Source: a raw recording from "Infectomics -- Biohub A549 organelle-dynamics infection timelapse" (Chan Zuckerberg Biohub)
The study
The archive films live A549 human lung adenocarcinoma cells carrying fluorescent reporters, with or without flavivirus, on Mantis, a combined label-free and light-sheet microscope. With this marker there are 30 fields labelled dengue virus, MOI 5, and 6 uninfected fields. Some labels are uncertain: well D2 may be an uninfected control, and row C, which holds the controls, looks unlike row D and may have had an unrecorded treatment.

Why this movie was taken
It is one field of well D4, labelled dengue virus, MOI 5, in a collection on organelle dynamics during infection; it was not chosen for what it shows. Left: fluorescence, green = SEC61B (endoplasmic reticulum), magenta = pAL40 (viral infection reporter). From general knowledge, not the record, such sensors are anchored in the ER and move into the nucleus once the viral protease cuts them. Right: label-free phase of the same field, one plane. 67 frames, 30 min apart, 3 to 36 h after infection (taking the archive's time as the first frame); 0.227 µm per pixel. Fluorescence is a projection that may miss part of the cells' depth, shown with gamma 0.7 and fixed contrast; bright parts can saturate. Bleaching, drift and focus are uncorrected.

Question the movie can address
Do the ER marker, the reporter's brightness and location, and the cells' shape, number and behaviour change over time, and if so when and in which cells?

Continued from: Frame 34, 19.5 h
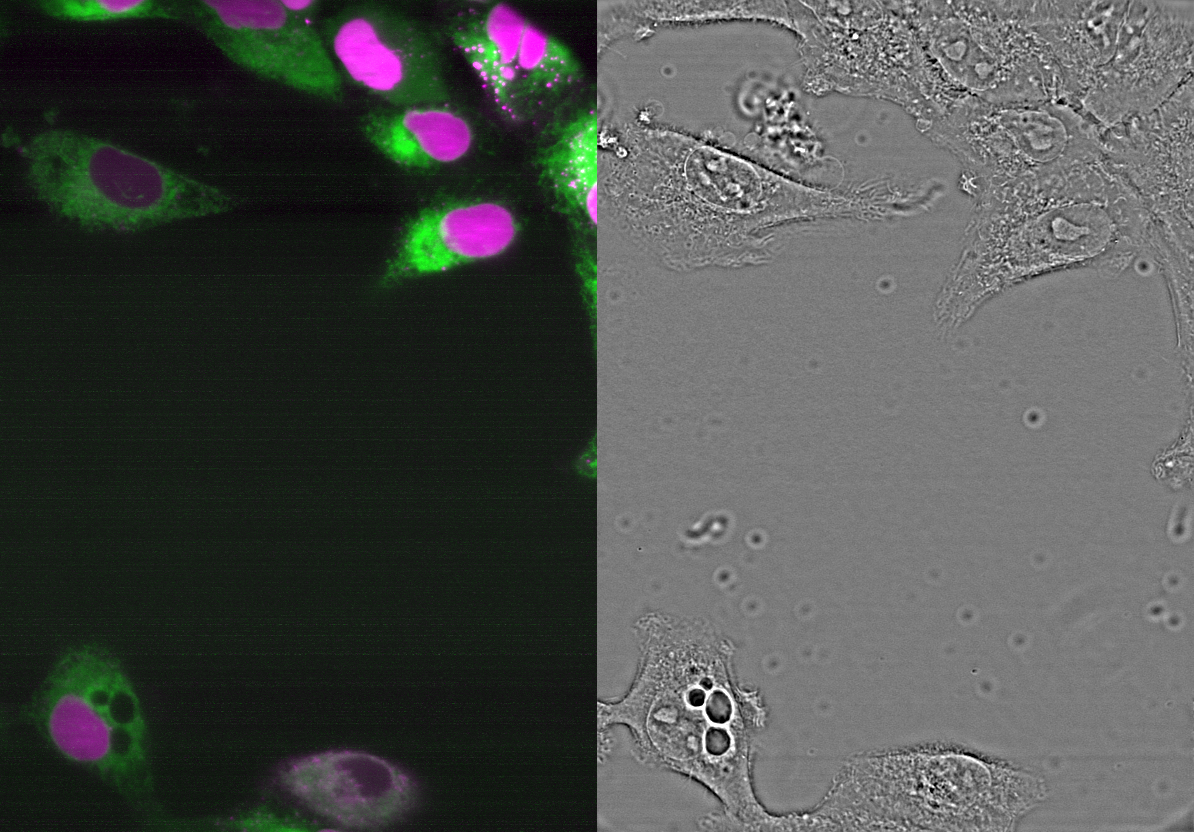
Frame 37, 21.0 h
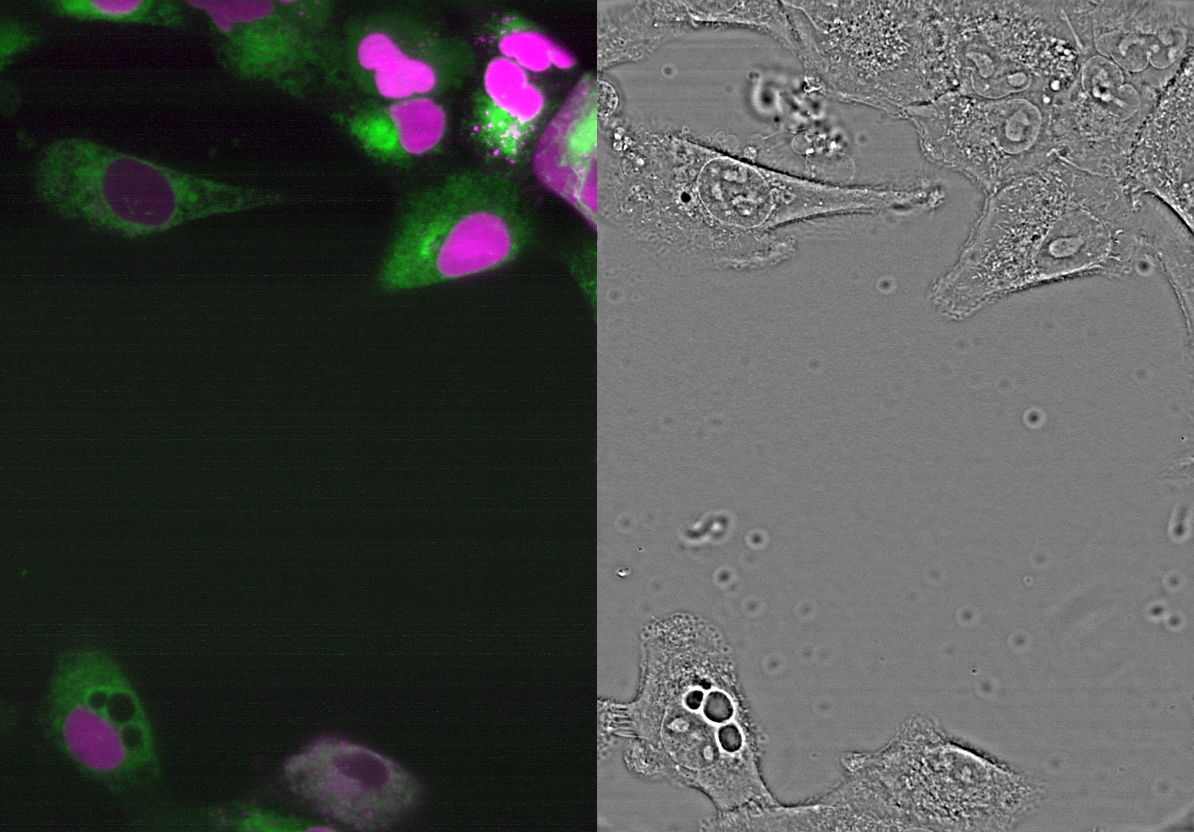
Activated cells keep pAL40 in their nuclei while ER and nuclear shape change quickly. The lower daughter's compact SEC61B-rich ER loosens from 20.5 h and by 21 h is spread more evenly and dimly as the cell broadens. Such compact, one-sided ER is common in activated cells of another infected field and uncommon in fields without activation, so infection probably favours it, but this reversal shows that cell shape also sets it. Its sister keeps compact ER. The neighbouring pAL40-rich nucleus bends and pinches where it presses against the sister's nucleus, probably mechanically.

The puncta-rich cell's divided signal resolves into two separate nuclei by 20.5 h, so one folded nucleus is unlikely; they may be daughters of the 17.5 h contraction, in one binucleate cell or two adjoining ones.

At the right edge, a bright nucleus is visible until 20.5 h, then pAL40 fills the cytoplasm at 21 h around coarse SEC61B. Mitotic envelope breakdown or nuclear rupture could release it, but another cell moving into view is possible. The lower-right nucleus stays darker than its cytoplasm, while the surviving left nucleus is about 2.5 times brighter than its own depleted cytoplasm.

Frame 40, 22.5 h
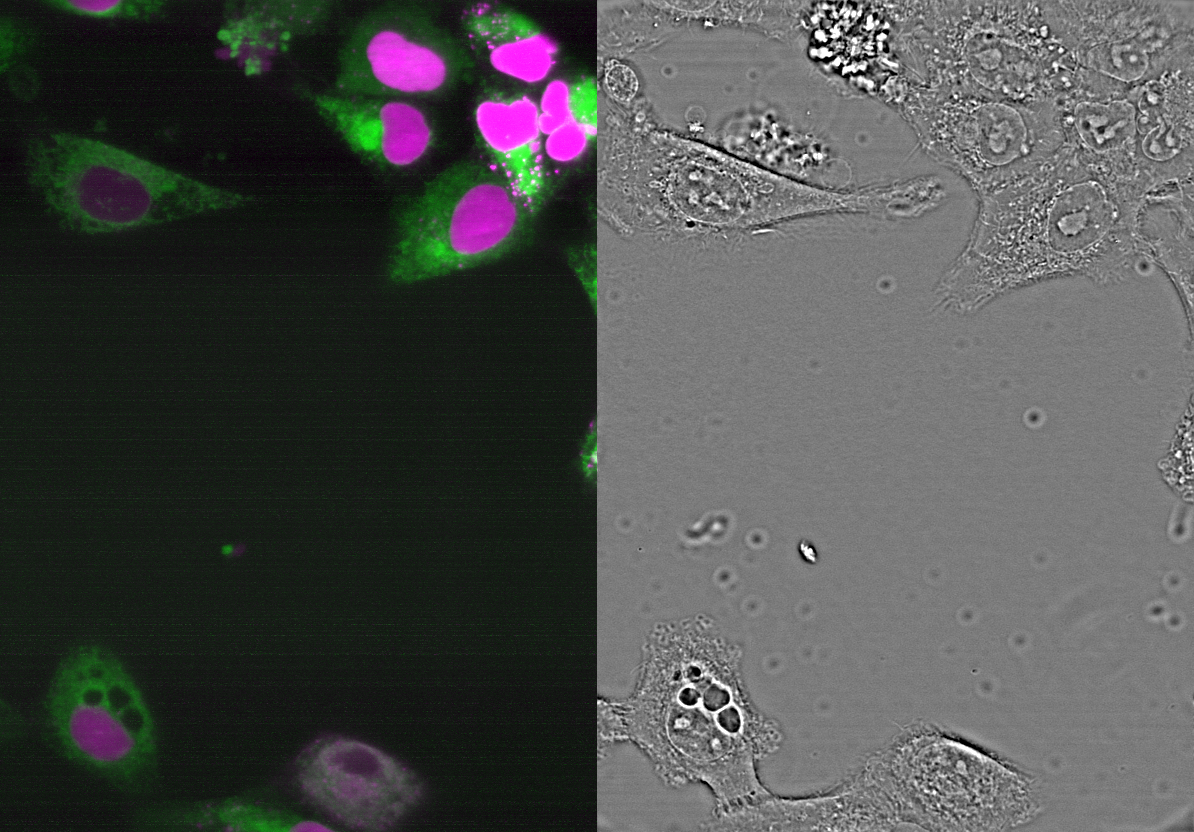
Reporter-positive cells are now following different fates. At the top edge, a cell with a pAL40-rich nucleus at 21 h swells into large blebs at 21.5 h, then breaks into a refractile cluster by 22 h with SEC61B fragmented among the pieces and its compact nuclear pAL40 lost. This is rapid, apoptosis-like death. It is apparently the first here of a cell with clearly activated reporter, so infection could contribute, but the earlier death came in a cell without clear activation.

The right-edge cell reverses its pAL40 release: signal fills the cytoplasm at 21 h, gathers inside a SEC61B-lined centre at 21.5 h, and occupies brilliant, lobed or paired nuclei by 22 h. Envelope breakdown and re-import at mitosis now seems likeliest; lasting rupture is unlikely.

The puncta-rich pair's nuclei move farther apart, favouring two cells. The bent neighbouring nucleus relaxes, supporting mechanical deformation. The lower daughter narrows, then respreads. The lower-right cell still shows no activation, and the surviving left cell keeps its weak pattern, a dim nucleus over a cytoplasm nearly empty of pAL40.

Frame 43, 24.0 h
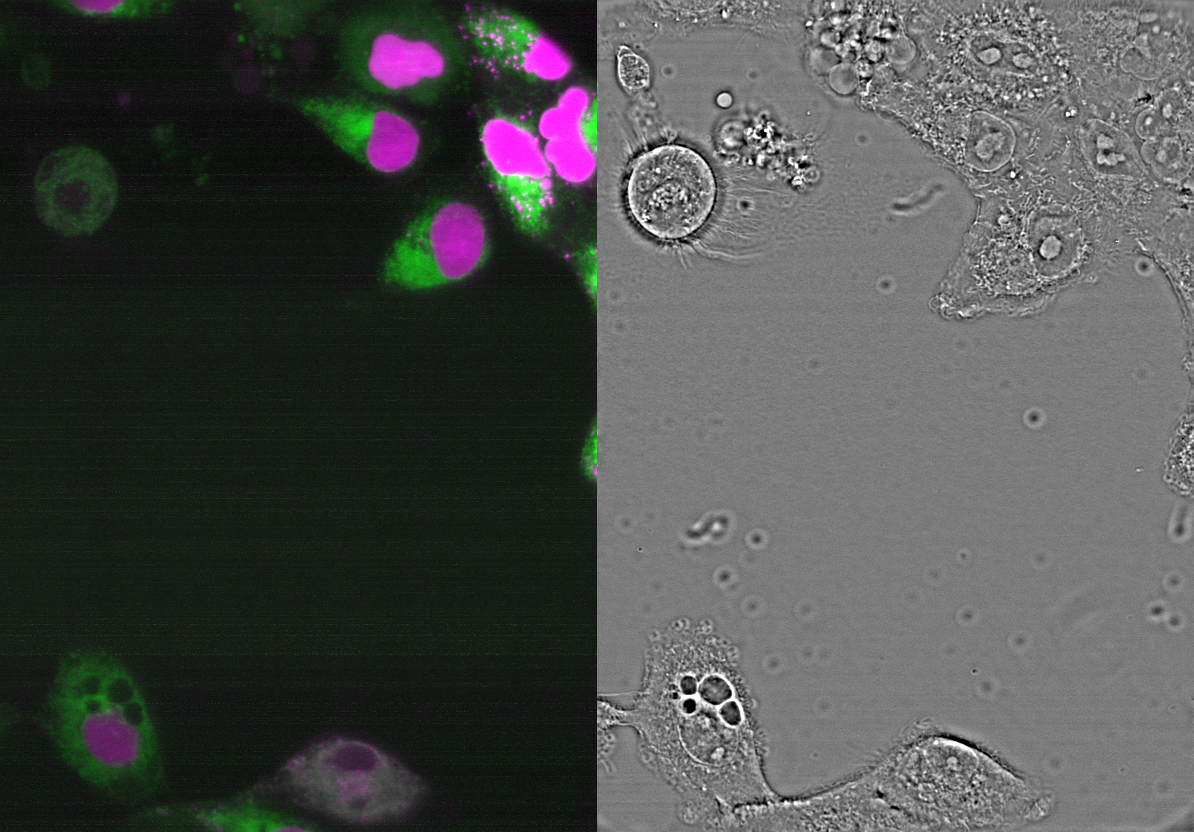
The surviving left cell, which carries only weak nuclear pAL40, is probably entering mitosis. It is still spread at 23 h, becomes teardrop-shaped by 23.5 h and is a smooth sphere on retraction fibres by 24 h. SEC61B now surrounds a dark central region without a crisp nuclear rim, and the nuclear pAL40 is no longer concentrated there, as expected if the envelope opens, the ER is displaced from the chromosomes and a freely soluble pool spreads through the cell. Its smooth outline differs from its partner's clumped death, and phase shows a central granular cluster but no clear chromosome plate, so early death or detachment remains possible.

The lower daughter's ER gathers beside its nucleus again from 23 h as the cell shortens, supporting a reversible, shape-linked arrangement. Its nuclear pAL40 persists.

The dead top-edge cell swells into pale blebs and loses most SEC61B signal, probably secondary membrane failure. The vacuolated cell remains activated while its vacuoles change size; the lower-right nucleus stays dim.

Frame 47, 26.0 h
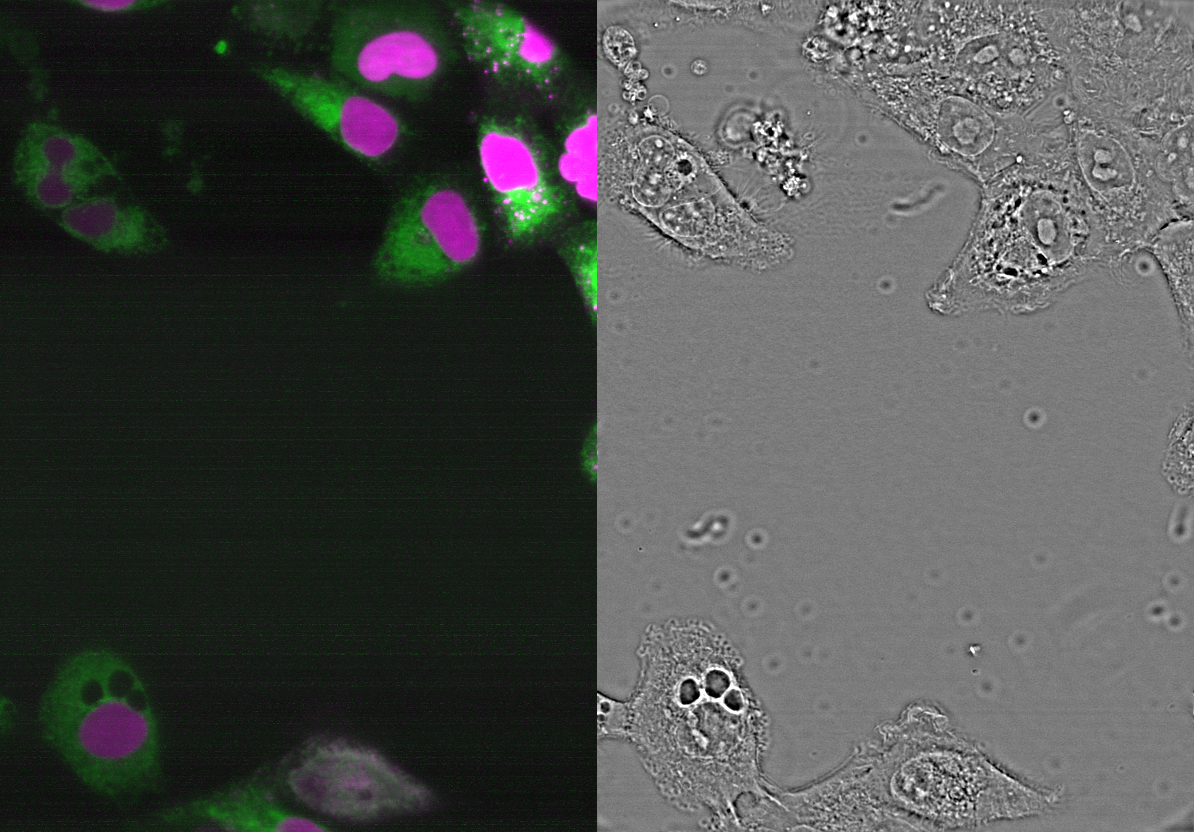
The surviving left cell completes mitosis, confirming that its rounding was not death. By 24.5 h two daughters lie side by side, already flattening, with one SEC61B-lined nucleus re-formed in each. Both nuclei re-collect pAL40 until they are about three times brighter than their cytoplasm, though far below the strongly activated cells. Uninfected cells keep nuclei at about half the cytoplasmic level, so this is probably a small pool of cut, soluble reporter re-imported after division. By 26 h the upper daughter's nucleus is two lobes joined by a neck. It was a single body at 24.5–25 h, so the constriction arose after the envelope had re-formed; a phase-dark vacuole, evident from 25 h, sits beside it and may indent it.

In the activated lower cell of the earlier daughter pair, phase-dark bodies become prominent around the nucleus at 26 h as SEC61B spreads outward. They are probably swollen vesicles or other organelles; infection stress is possible, but they must persist to count.

The lower-right cell's nucleus loses its dark contrast in pAL40 from 25 h as granular cytoplasm appears over it, so overlap explains this better than cleavage. The vacuolated cell stays activated while its vacuoles go from four to three, by fusion or shrinkage.

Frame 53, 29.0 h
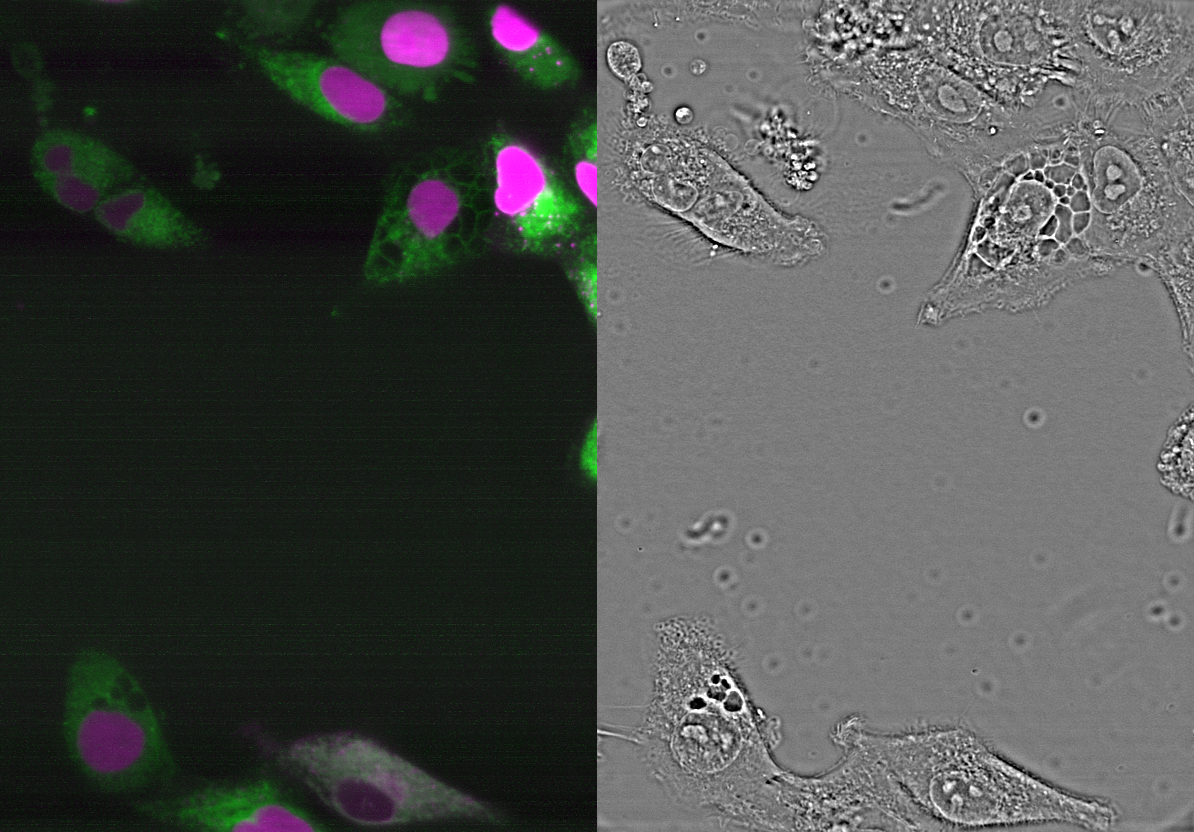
The activated lower daughter undergoes massive cytoplasmic vacuolation, so the bodies first prominent at 26 h were its early stage. They enlarge through 27-28 h into closely packed compartments around the nucleus, and SEC61B is reduced to a thin mesh between them. The nucleus indents and shrinks to a rounded teardrop, probably squeezed, but keeps its pAL40; the cell stays attached. Dilated ER would give SEC61B-lined walls, but so would ER trapped between swollen endolysosomes or macropinosomes. Zika virus, a related flavivirus, induces cytoplasmic vacuoles in neural progenitors [PMC9555206]; here the activated sister is largely spared, so infection alone does not explain the timing.

In the left pair, the upper daughter's nuclear lobes look almost separated by SEC61B, though a thin bridge may remain. The adjacent vacuole is still present at 28.5 h and gone by 29 h, too recently to tell whether it was causing the constriction.

The lower-right nucleus is clearly darker than its cytoplasm again, confirming overlap and no activation. The lower-left cell's vacuoles shrink while its nuclear pAL40 persists.

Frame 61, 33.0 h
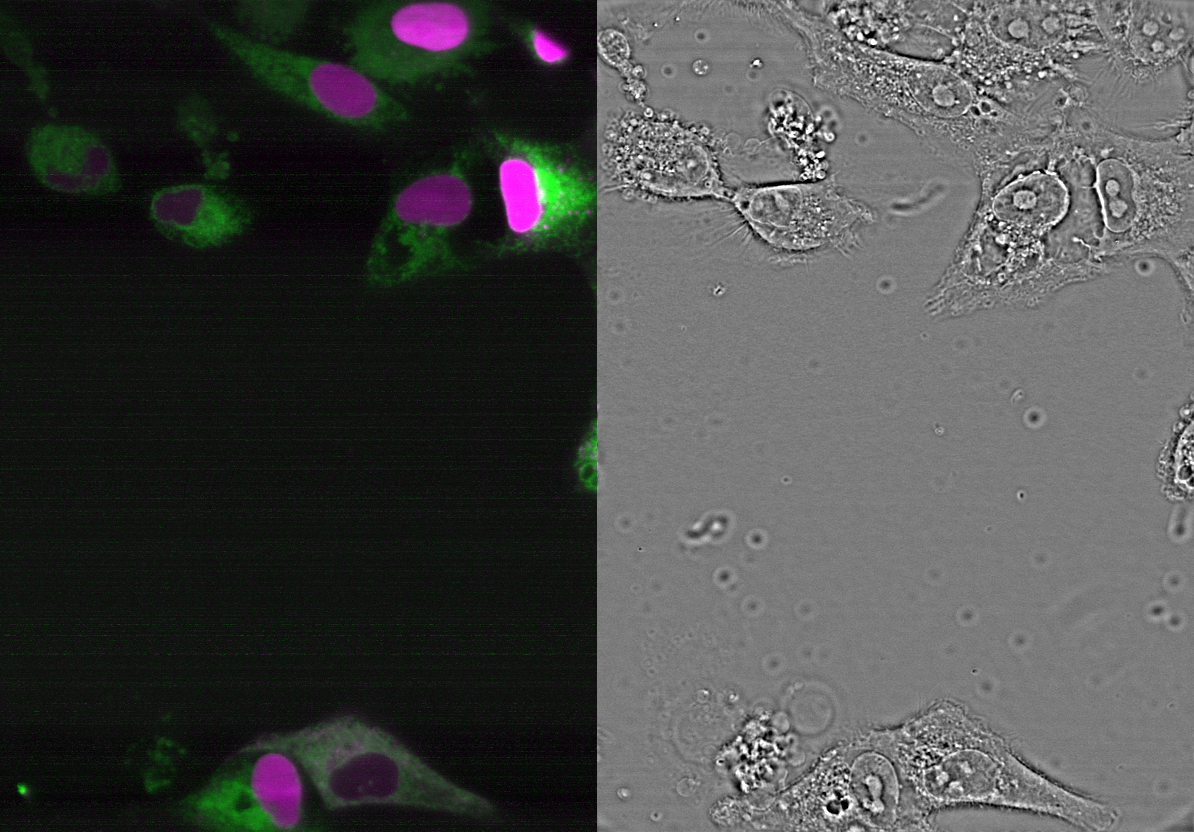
The two vacuolated, activated cells take different courses. The lower-left cell is still spread at 29.5 h but by 30 h has collapsed into refractile blebs around a nucleus that still holds pAL40; by 30.5–31 h SEC61B is fragmented and the nuclear pAL40 is lost, and pale blebs and fading debris follow by 32.5 h. This is a second rapid, apoptosis-like death after activation. Infection may contribute, though this cell had carried vacuoles since 6.5 h, before its reporter rose.

The heavily vacuolated daughter survives as its compartments merge. From 29.5 h the thin SEC61B-lined walls between them thin and disappear, small compartments giving way to a few large ones, and by 32 h a single clear space some 25 µm long, free of SEC61B and organelles, fills the cell between its nucleus and the neighbouring cell, with another near its tail. The volume is thus pooled rather than clearly cleared. Swollen endolysosomes, macropinosomes or dilated ER could all fuse this way. The nucleus widens into a smooth oval, perhaps as pressure on it evens out; its pAL40 dims but stays nuclear, through dilution or bleaching.

The upper left daughter's nucleus becomes one continuous curved body by 30 h, so its earlier lobes were a reversible constriction rather than separate nuclei. The left daughters pull apart from 31.5 h, joined by a thin strand that could be a persistent cytokinetic bridge or an adhesion tether. Their nuclei keep weak pAL40 above an almost empty cytoplasm, while the lower-right nucleus stays darker than its cytoplasm.

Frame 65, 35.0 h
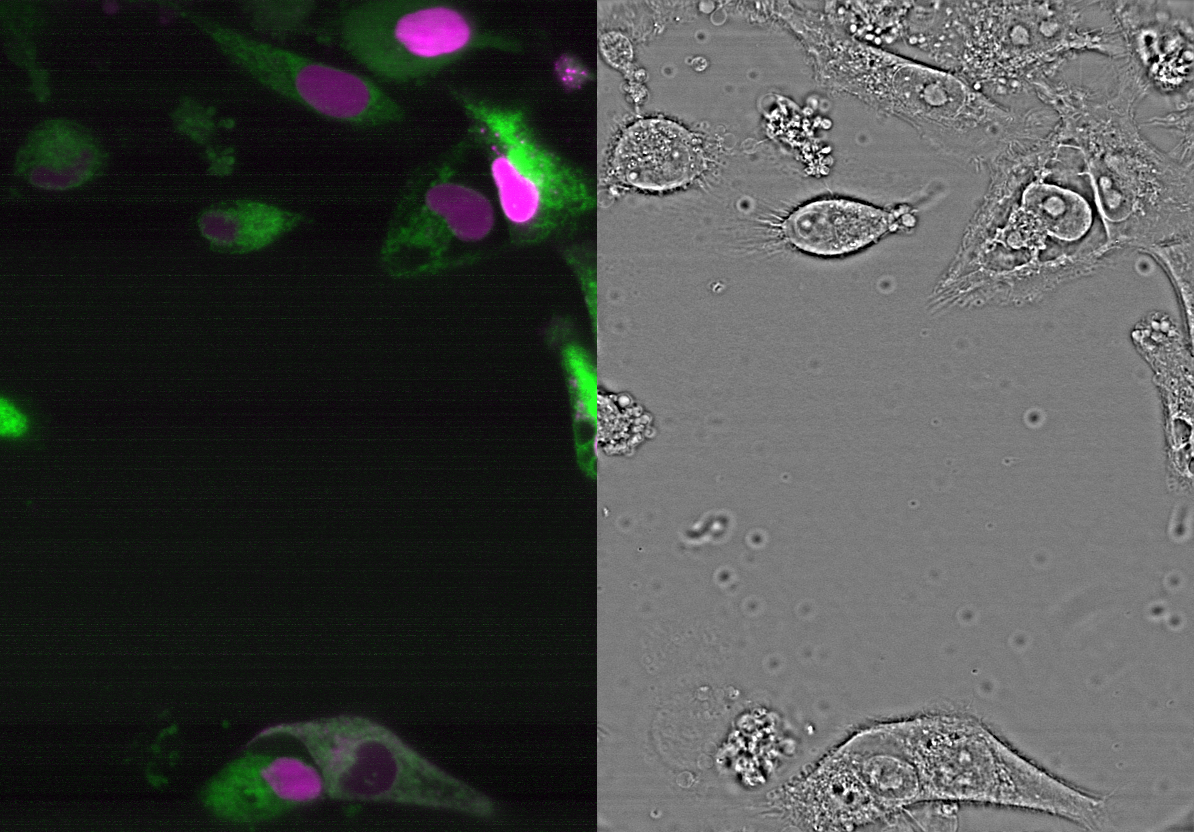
The left daughters finally separate. Their strand lengthens and thins through 34.5 h and is gone by 35 h. The lower daughter is then narrow, with retraction fibres and a smaller nucleus, while the upper one rounds. Pulling probably broke a late cytokinetic bridge or tether. Both nuclei hold only weak pAL40, but still more than their depleted cytoplasm; the lower-right nucleus is the reverse, about half as bright as its cytoplasm.

The vacuolated daughter keeps its large merged spaces: clear, SEC61B-free regions remain between the nucleus and the neighbouring cell and near the tail, crossed by a few thin strands, while ER and vesicles crowd into the remaining cytoplasm. The nucleus indents from 34 h against that crowded side, supporting mechanical pressure. Its neighbour's brilliant nucleus turns pear-shaped as SEC61B-rich ER extends into a process with pAL40 puncta, suggesting active reshaping rather than death.

At the upper-right corner, a refractile clump holding pAL40 puncta appears at 34 h, probably a dead cell. The nearby bright nucleus persists to 34.5 h, so the clump is not simply its remains. A SEC61B-rich blebbed cluster enters at the left edge; its earlier fate was out of view.

